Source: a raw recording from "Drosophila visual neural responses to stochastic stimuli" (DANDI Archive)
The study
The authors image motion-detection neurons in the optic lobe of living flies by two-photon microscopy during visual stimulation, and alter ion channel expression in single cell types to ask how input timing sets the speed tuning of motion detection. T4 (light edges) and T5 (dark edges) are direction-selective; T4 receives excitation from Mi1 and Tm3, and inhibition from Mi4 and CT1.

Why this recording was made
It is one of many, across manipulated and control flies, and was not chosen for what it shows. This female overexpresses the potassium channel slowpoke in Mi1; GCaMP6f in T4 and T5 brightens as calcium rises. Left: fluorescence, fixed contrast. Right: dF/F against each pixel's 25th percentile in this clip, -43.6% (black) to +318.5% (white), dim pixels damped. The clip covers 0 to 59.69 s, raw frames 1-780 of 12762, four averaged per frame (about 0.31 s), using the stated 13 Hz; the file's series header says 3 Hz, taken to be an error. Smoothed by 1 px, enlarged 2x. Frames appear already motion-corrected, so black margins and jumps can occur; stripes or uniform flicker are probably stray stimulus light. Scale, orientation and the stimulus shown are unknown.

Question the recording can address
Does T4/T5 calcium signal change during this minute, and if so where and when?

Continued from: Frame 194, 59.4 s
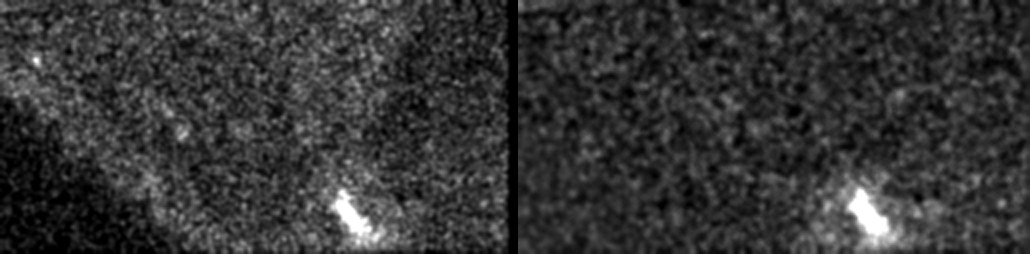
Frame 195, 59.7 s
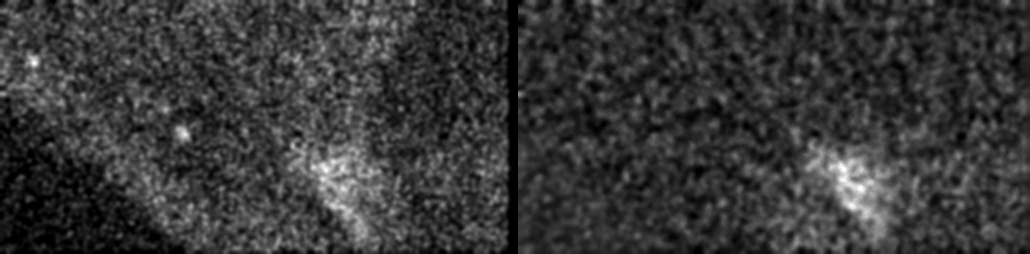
T4 processes, most likely, in the fifth active group lose much of their peak calcium signal by 59.7 s, while weaker activity extends further inward from the field's edge. GCaMP6f changes from one intense, elongated patch to a broader, dimmer cloud with several small foci, centred deeper in but overlapping the old site. The first processes are probably clearing calcium while retinotopic neighbours respond more weakly, and the foci may be boutons or dendritic twigs. The old site loses more than half its signal in about 0.3 s, much as in the earlier travelling episodes.

The stable process is sharp and the border-strip spot holds its place, so a shift of the whole tissue does not explain the change.

The first episode went through the same sequence at 11.4 to 11.7 s, 48 s earlier, and stray light is again rising, as a light edge in mid-sweep would make it. Such close repetition is hard to explain by a drifting object. The clip ends before the wave can be followed across the field.

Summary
T4 and T5 neurons compute motion direction by comparing the timing of inputs from neighbouring points in visual space. Their retinotopic order means a moving edge should excite neighbouring cells in turn. GCaMP6f shows them near resting calcium for most of this minute, interrupted by five local waves.

Each wave came while stray light in unlabelled space was changing slowly, as if an edge were crossing the screen. With rising light, the first (10.8 to about 14 s) entered at one edge of the field and crossed to the opposite edge in about 2.5 s; the border strip rose by 80 to 90% at 12.9 to 13.2 s. With falling light, the second (23.4 to about 25.5 s) followed part of the same path in the same direction. The third (33.5 to 35.1 s, rising light) and fourth (46.2 to 47.4 s, falling light) ran the opposite way, for most of their course along a neighbouring path beside the dimmer zone. The fifth (from 59.1 s, rising light) repeated the first and was cut off by the end of the clip. Sequential recruitment of T4 by light edges and T5 by dark edges is the likeliest explanation; a drifting object is now unlikely.

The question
Yes, calcium signal changes. Against quiet neuropil at 0.0 and 28.9 s, compact regions rise by about 150 to 350% at the sites measured, for example at 12.3, 24.0, 34.8, 46.5 and 59.4 s. Activity lies in two neighbouring paths within and beside the dense band next to the dimmer zone, plus the border strip in the first wave. Each path is travelled in one direction, and tissue stays quiet under steady light, bright or dark.

A control fly with the Mi1 driver alone shows travelling responses at nearly the same clock times, with the direction of travel reversing between the first two waves and the third. So the timing and the reversal come from the stimulus, not from slowpoke. T4 or T5 identity is inferred from the sign of the light change, since no stimulus record is available. Absolute direction, layer number and any slowpoke effect cannot be assigned from this clip.

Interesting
1. Sweeps begin about every 12 s and run light, dark, light, dark, then light again, with the fifth wave matching the first 48 s later. A cycle of light and dark edges in two opposite directions is likely. Confidence is high for locking to the stimulus and moderate for this design; the stimulus log would settle it.

2. Waves with rising and falling light share a path, while opposite directions mainly use neighbouring paths. In other work T4 and T5 terminals of one preferred direction share a lobula plate layer, and adjacent layers hold opposite directions (PMC5582866), so these are probably two such layers. Confidence is moderate; edges along the other axis and anatomical labels would test it.

3. The border strip joined the first wave only, although the second followed part of the same path. It may hold T4 processes, or T5 there may not have been reached. Confidence is low; later light and dark edges in this direction would show whether the difference repeats.

